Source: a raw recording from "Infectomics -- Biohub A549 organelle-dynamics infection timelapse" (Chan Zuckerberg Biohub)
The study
Live A549 human lung adenocarcinoma cells carrying fluorescent reporters are imaged in 3D over time on Mantis, a correlative label-free and light-sheet microscope. With this marker, 81 fields each were filmed of uninfected (well B2), dengue virus (B3, MOI 5) and Zika virus (B4, MOI 5) cells.

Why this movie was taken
It is one field of the dengue well, part of a systematic collection and not chosen for what it shows; it may be uneventful. Left panel: fluorescence, green = CAAX-mScarlet (plasma membrane), magenta = H2B-IFP (nucleus). Right panel: label-free phase of the same field, one plane. There are 11 frames, 120 min apart, from 5 to 25 h after infection (taking the archive's 'hours post perturbation' as the first frame); 0.260 µm per pixel. No channel reports which cells are infected. Fluorescence is a projection that may not span the cells' whole depth, shown with gamma 0.7 and fixed contrast; the brightest parts can saturate. Bleaching, drift and focus were not corrected. Fields of one well can overlap, so they are not independent replicates.

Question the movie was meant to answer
What, if anything, changes in the cells' membranes, nuclei, shape and number during these hours of dengue exposure, and does it differ from uninfected or Zika-exposed wells?

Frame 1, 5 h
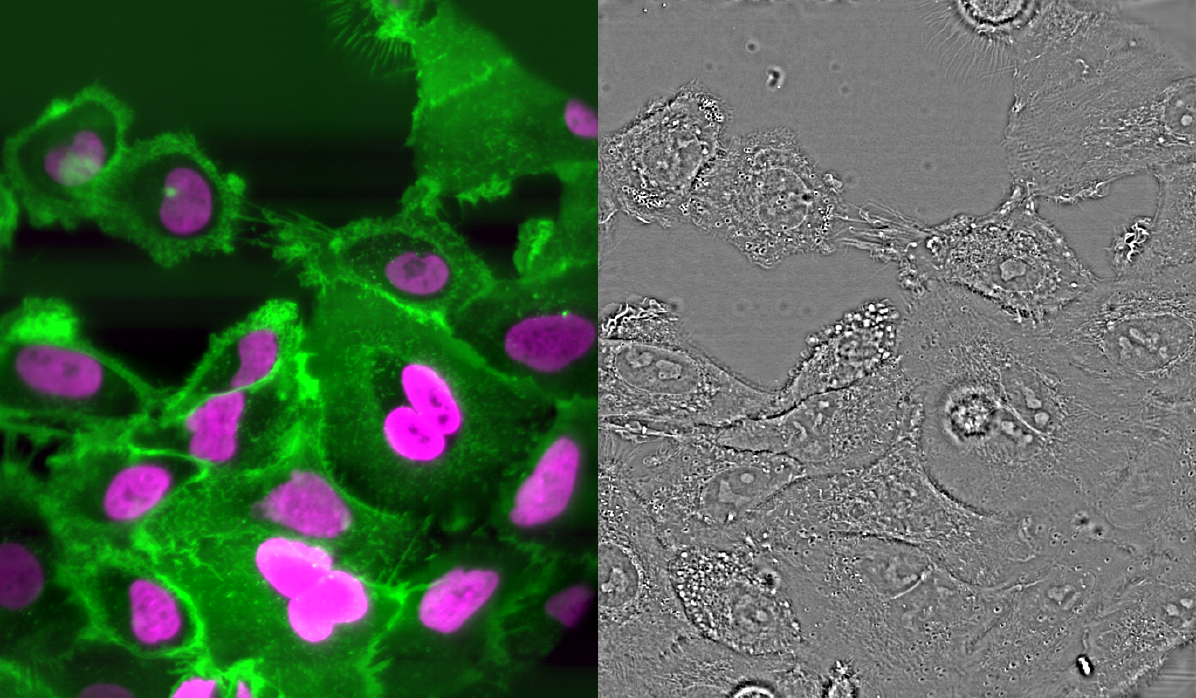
These are A549 cells, an adherent lung adenocarcinoma line that crawls, divides and forms loose epithelial contacts. Prenylated CAAX-mScarlet marks the plasma membrane and some internal membranes, while H2B-IFP marks chromatin. In other work, dengue enters by endocytosis, then translates and copies its RNA on remodelled ER, with new virus typically released from about half a day onward. A549 cells can also mount an interferon response. The movie asks whether any of this alters cell shape, nuclei or survival, although no reporter identifies infected cells.

At 5 h, the population is attached and mostly well spread, forming a patch beside open substrate. Free edges carry membrane ruffles and fine protrusions, and thin strands bridge two neighbours, so adhesion and edge remodelling look active. Two cells at the gap hold a CAAX-rich patch beside or over the nucleus, probably Golgi or recycling endosomes. Ploidy already varies: one very large, flat cell has two closely apposed, H2B-bright nuclei, and another has a bright multilobed cluster, probably from earlier failed divisions, which are common in tumour lines. Phase shows several granule-rich cells, perhaps with lipid droplets or vesicles, and a rounded cell at the patch's upper edge with radiating fibres, either mitotic or detaching. This early, none of these features can be assigned to dengue.

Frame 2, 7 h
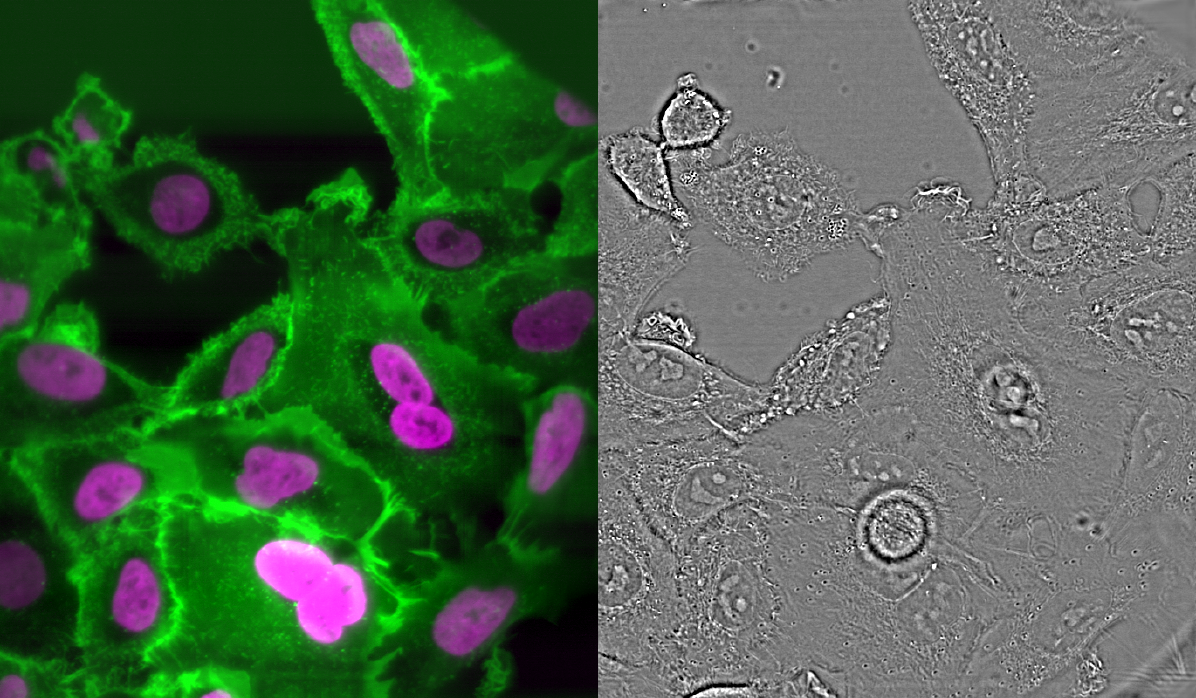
The patch is still growing and closing its gap. One of the two gap cells appears to have divided: the cell at the far end has been replaced by two small, compact cells that touch at a narrow contact, each with a small H2B nucleus and sharp phase borders. They are probably daughters that have not yet respread.

The binucleate giant has pushed a broad lamella into the gap, ending in a ruffle where strands once bridged neighbours. At the patch's upper edge, the rounded cell with radiating fibres has gone and a spread cell with an elongated nucleus lies in its place; it is probably that cell, or a daughter, respreading along its old retraction fibres. Nearly every nucleus is dimmer in H2B, many by a quarter to a half, and nuclei in uninfected fields dim too, so bleaching explains this better than lost chromatin.

Phase now shows a rounded body beside the multilobed nuclei, with no distinct H2B signal of its own. One nearby nucleus is hard to trace, so this may be a rounded mitotic or dying cell lying above the projected depth. Nothing here points specifically to dengue.

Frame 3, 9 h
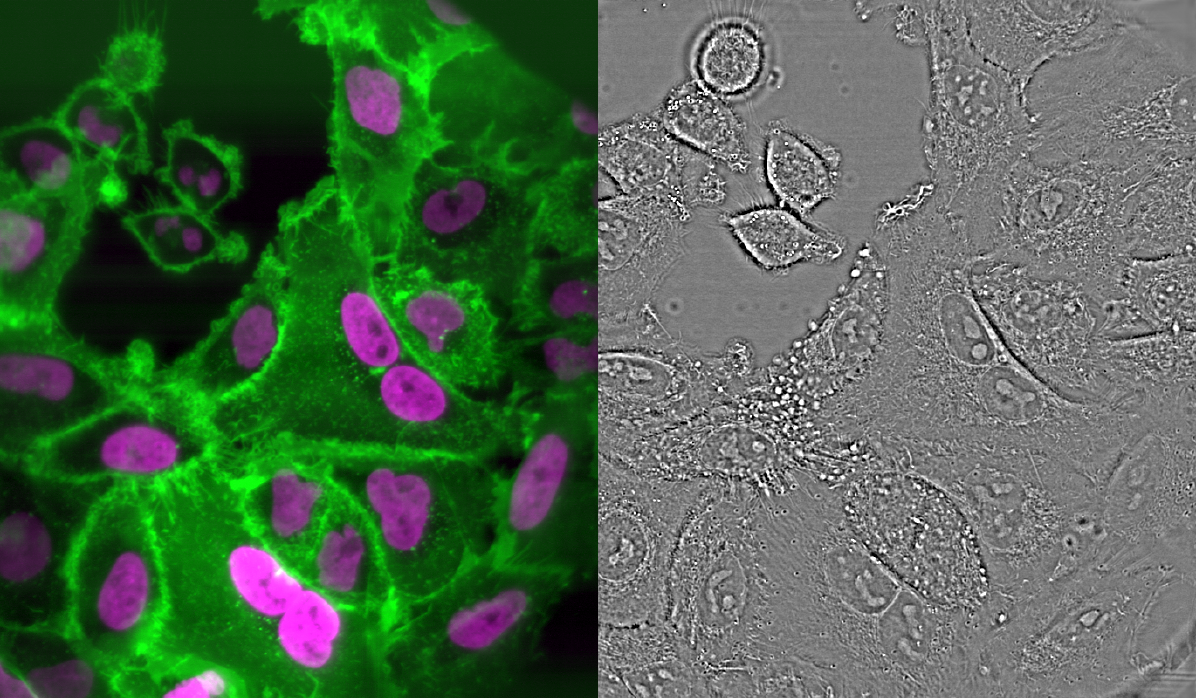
Proliferation continues four hours into filming, so dengue exposure has not halted the cell cycle across this field. The spread cell that stood in the gap has probably divided: two small, compact cells, joined at a narrow contact, now occupy its place. At the patch's right edge, one large nucleus has been replaced by two smaller ones facing each other, probably a further division. The earlier pair beside the gap has flattened and rejoined its neighbours, supporting the reading that they were daughters in early G1.

The rounded body near the multilobed nuclei was probably mitotic rather than dying. Two similar, irregular nuclei now lie there with CAAX-marked membrane between them, as expected if daughters have settled and are rebuilding adhesions. The neighbour with the lobed nucleus appears to have crawled aside.

Another rounded cell with radiating fibres sits at the patch edge; without a clear H2B signal, its mitotic or dying state is unresolved. The cell flanking the giant, already granular at 5 h, now holds many more refractile granules, gathered towards its rear, perhaps lipid droplets or vesicles, but this is not specific to infection.

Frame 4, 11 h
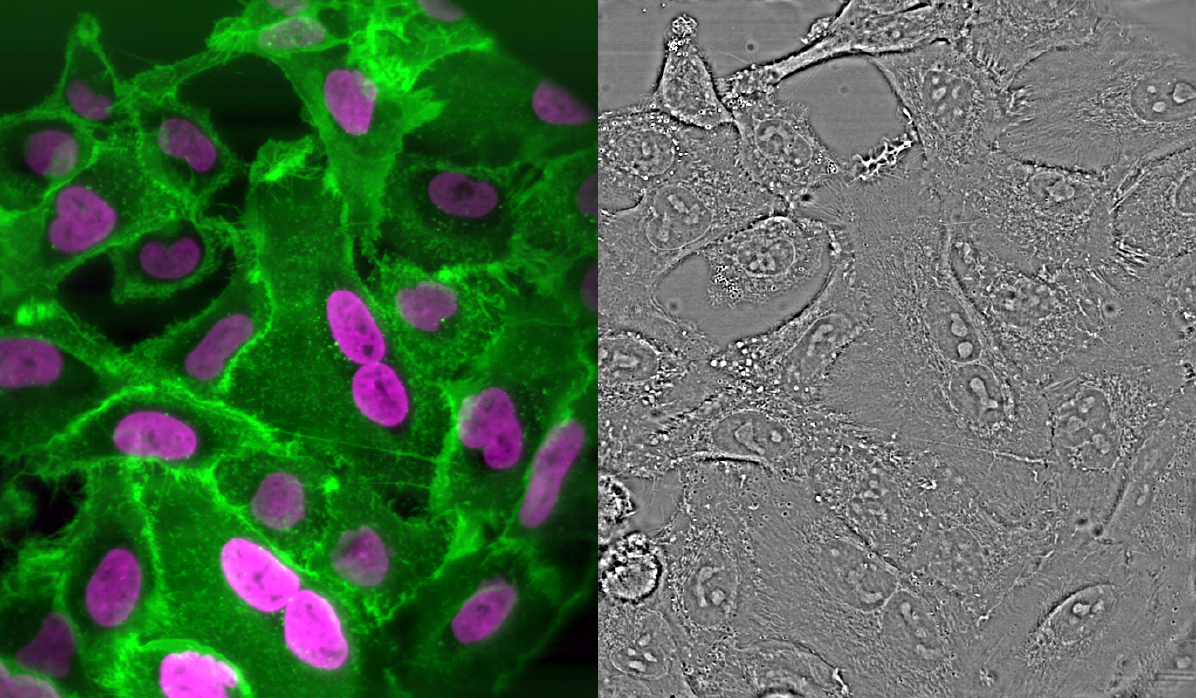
The patch is still closing its gap, by spreading of new daughters and migration of older cells. The compact pair from 9 h has flattened and separated, and each small, fragmented-looking H2B signal is now one larger, kidney-shaped nucleus. This fits chromatin decondensing and the nucleus expanding in early G1. The nuclei near the multilobed giant are also rounder and farther apart, supporting a completed division there.

The binucleate giant has driven its lamella farther into the gap behind a dense CAAX-rich ruffle, and its two nuclei now sit closer to that axis, probably turned by cytoskeletal tension. Its flanking cell shows fewer refractile granules, so the accumulation noted at 9 h was transient or shifted in depth.

Two rounded, granular bodies have appeared at the patch's left margin, where a flat nucleus lay earlier. Their H2B is not visible, probably because they sit above the projected depth, so division or death is unresolved. The rounded edge cell is gone and may have respread. No clear dengue-specific damage is visible.

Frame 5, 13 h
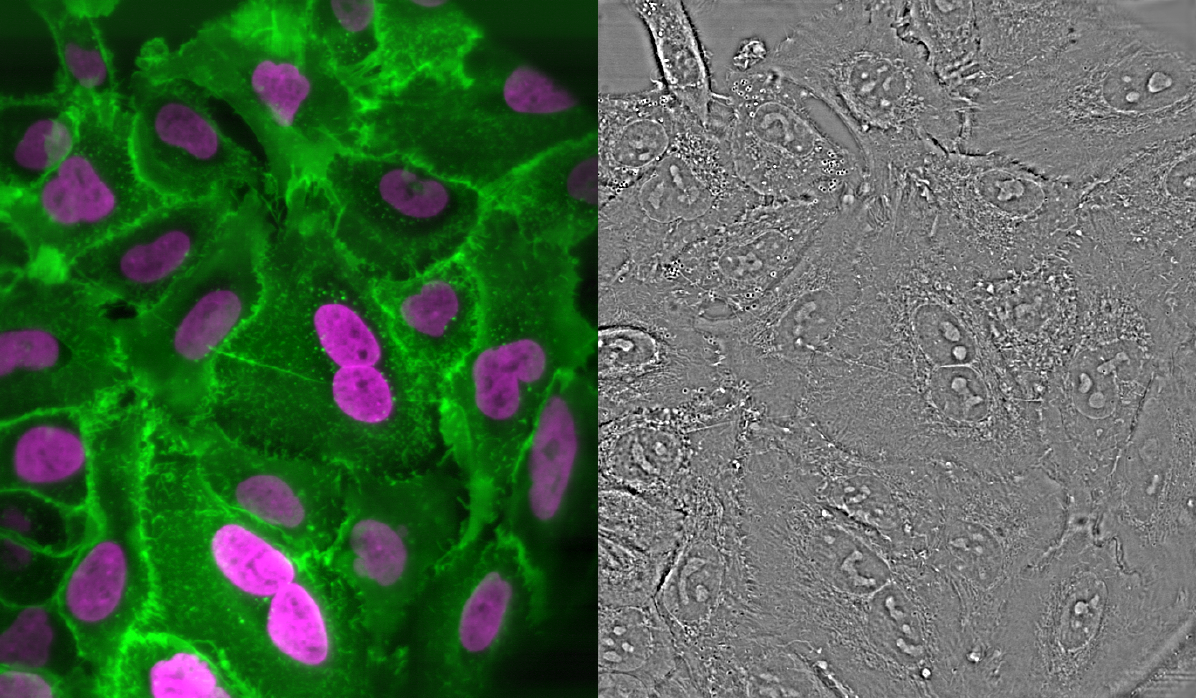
The patch has nearly sealed its gaps, and protruding cells are becoming cells held by neighbours. The daughter with the kidney-shaped nucleus has spread until CAAX-marked borders meet its neighbours, closing most of the space around it, while its sister has narrowed the upper gap to a slit. The giant has lost its ruffle where its lamella meets the cell opposite, and fine protrusions now mesh there. This resembles contact inhibition of locomotion, in which contact suppresses the leading edge, though junctions themselves are unlabelled.

At the left margin, two small cells with dim H2B nuclei now lie where the rounded bodies were, so those bodies were probably a dividing pair rather than dying cells. A flat cell nearby seems to have crawled beside them, shifting its nucleus by about 28 µm.

Phase shows more round vesicles or droplets in several cells near the closing gap. Dengue, lipid storage or stress could each contribute, but no cell is visibly dying.

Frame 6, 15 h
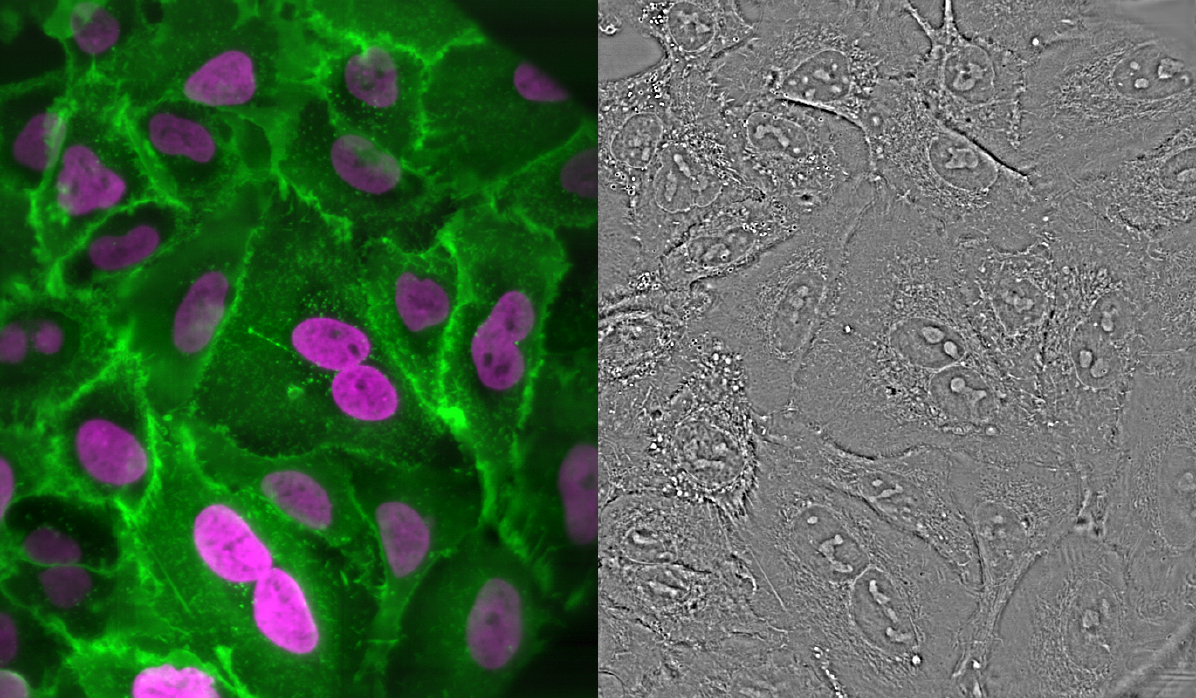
The patch has become almost continuous, yet its cells still rearrange inside it. The last slit above the giant has sealed, and CAAX-marked borders now meet there.

Movement is fastest at the left. A granule-rich cell has pushed between neighbours and now shows a sharp CAAX border on one side and a fringe of spiky processes in phase, probably filopodia or retraction fibres. The elongated nucleus below it is no longer in place, so which of the two cells moved there is uncertain. The dim-H2B pair has shifted inward with membrane still between its nuclei, supporting recent division. At the margin, one cell's H2B now appears as two small round lobes joined by fainter signal, with no CAAX border between them, so a deeply lobed nucleus is likelier than two separate daughters.

The giant's nuclei have rotated, and its thin CAAX strand no longer reaches the neighbour's border, so it has probably detached or retracted. The refractile vesicles near the moving cell could reflect lipid storage, stress or infection; no cell is visibly dying.

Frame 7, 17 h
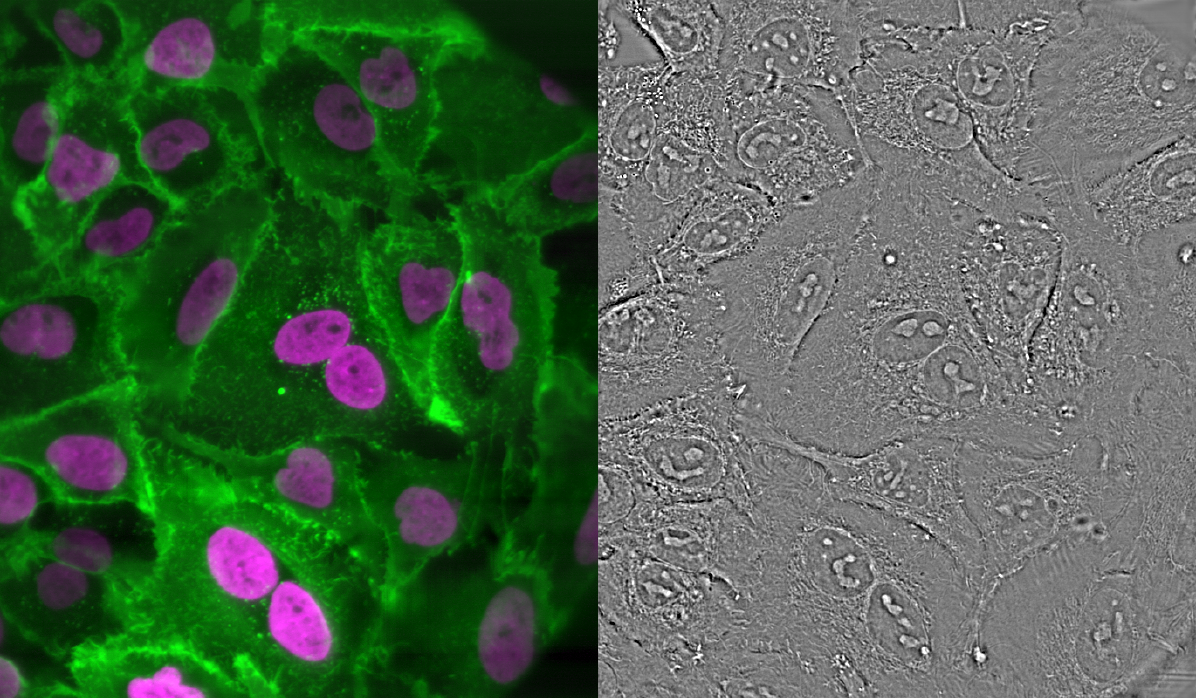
Contacts in the crowded patch keep remodelling, and several cells now pull back rather than spread. To the right of the upper giant, the long CAAX-rich border that reached down between cells at 15 h now ends in a pointed tip, and phase shows a sharper edge and more granules in the cell there. This suggests tail retraction by actomyosin, though shoving by neighbours could contribute. The granule-rich cell at the left has shifted outward, lost most of its spiky fringe and vesicles, and now has a straight CAAX border, as if under tension. Above the giant, two neighbouring nuclei have drawn together, from about 23 to 15 µm apart, mainly because the nearer cell moved about 13 µm.

At the left margin, the two-lobed nucleus has become one larger, notched nucleus, still with no membrane between its halves, as expected of a single cell whose nucleus is changing shape. The giant's strand has gone. No visible death or clear dengue effect appears.

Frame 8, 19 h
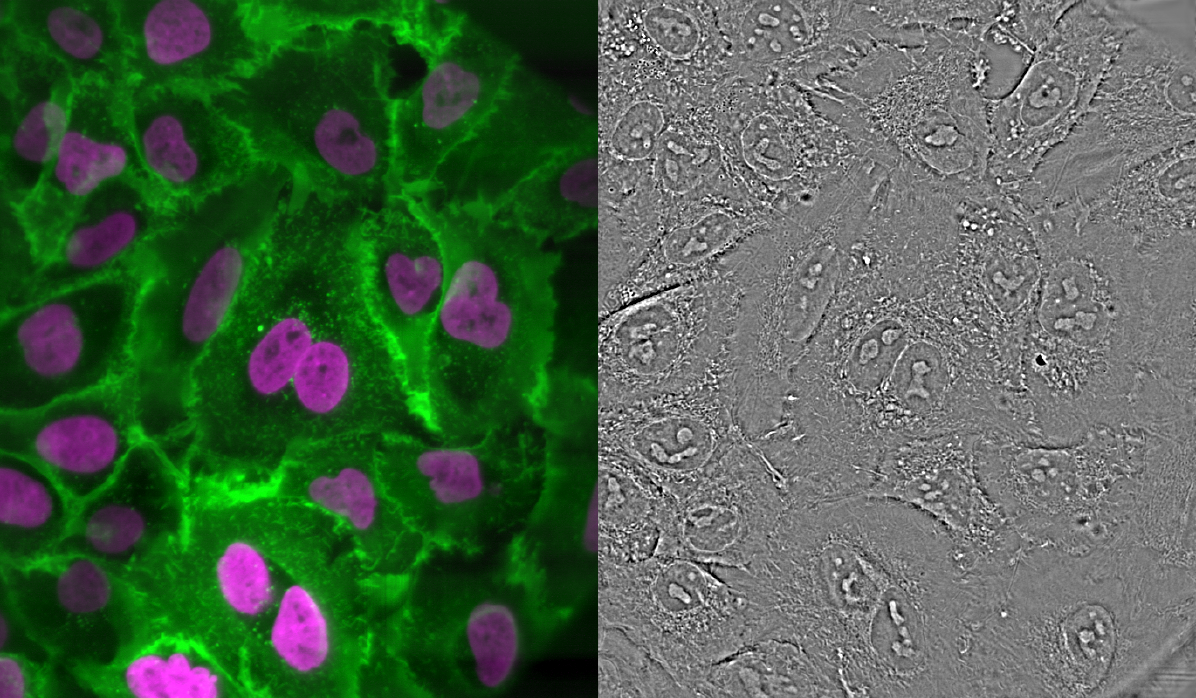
Traction inside the nearly closed sheet is being redistributed as cells let go of some contacts and form others. The small cell wedged between the two binucleate giants has withdrawn the long process it held between them. Its nucleus has moved about 11 µm away and become more indented, and phase shows only short fibres near the old tip. The giants now meet in that space along a dense CAAX-rich band, probably a ruffle or folded, overlapping membrane. The upper giant's nuclei have rotated and pressed together, as expected if cytoskeletal forces on them changed.

Higher up, the paired nuclei from 17 h have parted, from about 15 to 30 µm, with a CAAX border between them and a small opening beside the departing cell, so their approach was only a passing encounter. At the left, the dim-H2B pair has also separated, with a border between them, supporting two independent daughters.

A few cells keep refractile granules, but none visibly divides or dies, so 19 h of exposure has caused no obvious cytopathic effect here.

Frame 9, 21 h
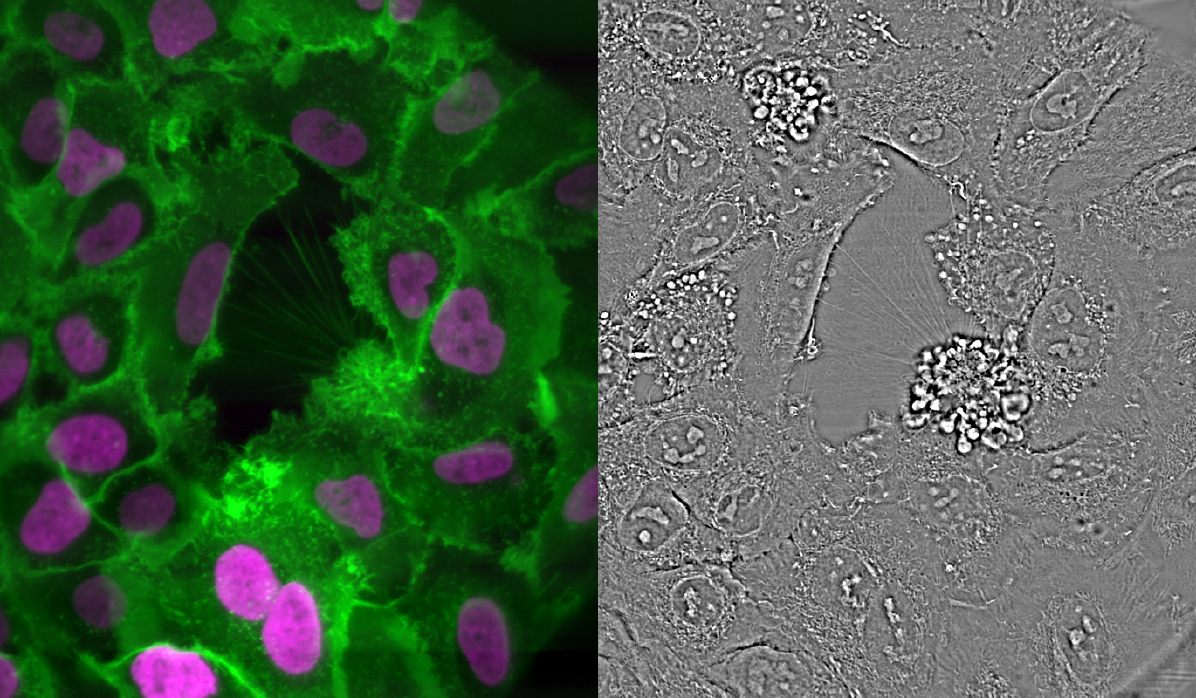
The sheet has lost one of its largest members: the upper binucleate giant has collapsed towards one side of its territory, reopening roughly 1,300 µm² of bare substrate. Its CAAX-marked retraction fibres fan across that space, still tethered where the cell had adhered. It now forms a mound covered in grape-like blebs, with neither nucleus visible in the H2B projection. A second cell, above and to the left, has turned into a similar blebbing cluster, and its nucleus has also disappeared.

Such blebbing, driven by actomyosin contraction, makes apoptosis the leading explanation, but rounded cells here have divided before, so mitosis with heavy blebbing remains possible while chromatin is out of view. Dengue or the interferon response could contribute, though neither is shown.

Neighbours now have free edges. The lower giant's dense CAAX band has broken into folded clumps, perhaps relieved of contact, and its nuclei have moved together. Beside the gap, the narrow cell with a heart-shaped nucleus, which had a tapered tail against the giant, carries a spiky margin and more round vesicles, as does a cell at the left.

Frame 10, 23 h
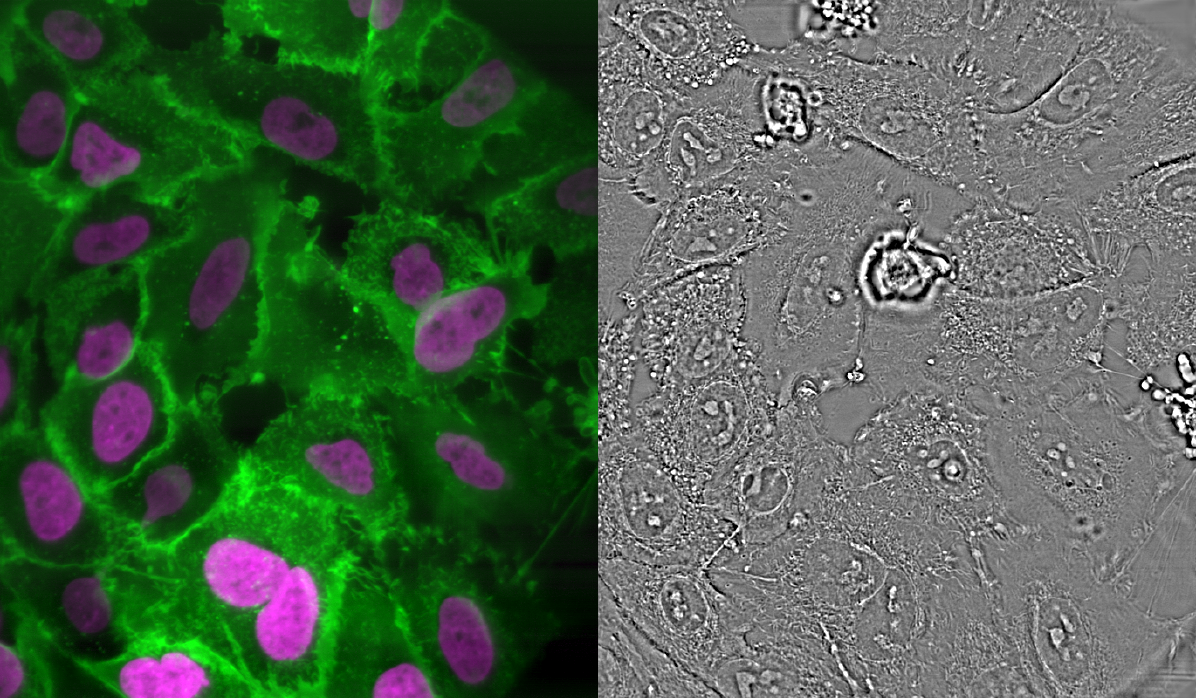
Cell death is now the better reading of the two blebbing cells from 21 h, and more cells are following. Each appears to have shrunk to a compact, dark-rimmed body with no H2B nucleus in the projection and no daughters beside it, which favours apoptosis over mitosis. The upper giant's probable remnant has been carried into its former space. Two more blebbing clusters have appeared, at the upper and right margins. Each lies near where a nucleus has vanished, and retraction fibres fan over bare substrate below the right-hand one.

Survivors are quickly resealing the sheet, cutting the central bare area to about a third. A large neighbour of the lost giant, with a kidney-shaped nucleus but not the young daughter seen earlier, has repolarized, spreading a thin lamella across most of the gap while its opposite edge withdraws, leaving fibres and small holes. Released contact inhibition probably drives this.

Clustered loss after a quiet stretch fits delayed dengue cytotoxicity or cytokine signalling. Two uninfected fields imaged the same way show no comparable death by this time, which makes phototoxicity alone less likely, though so few fields cannot exclude it.

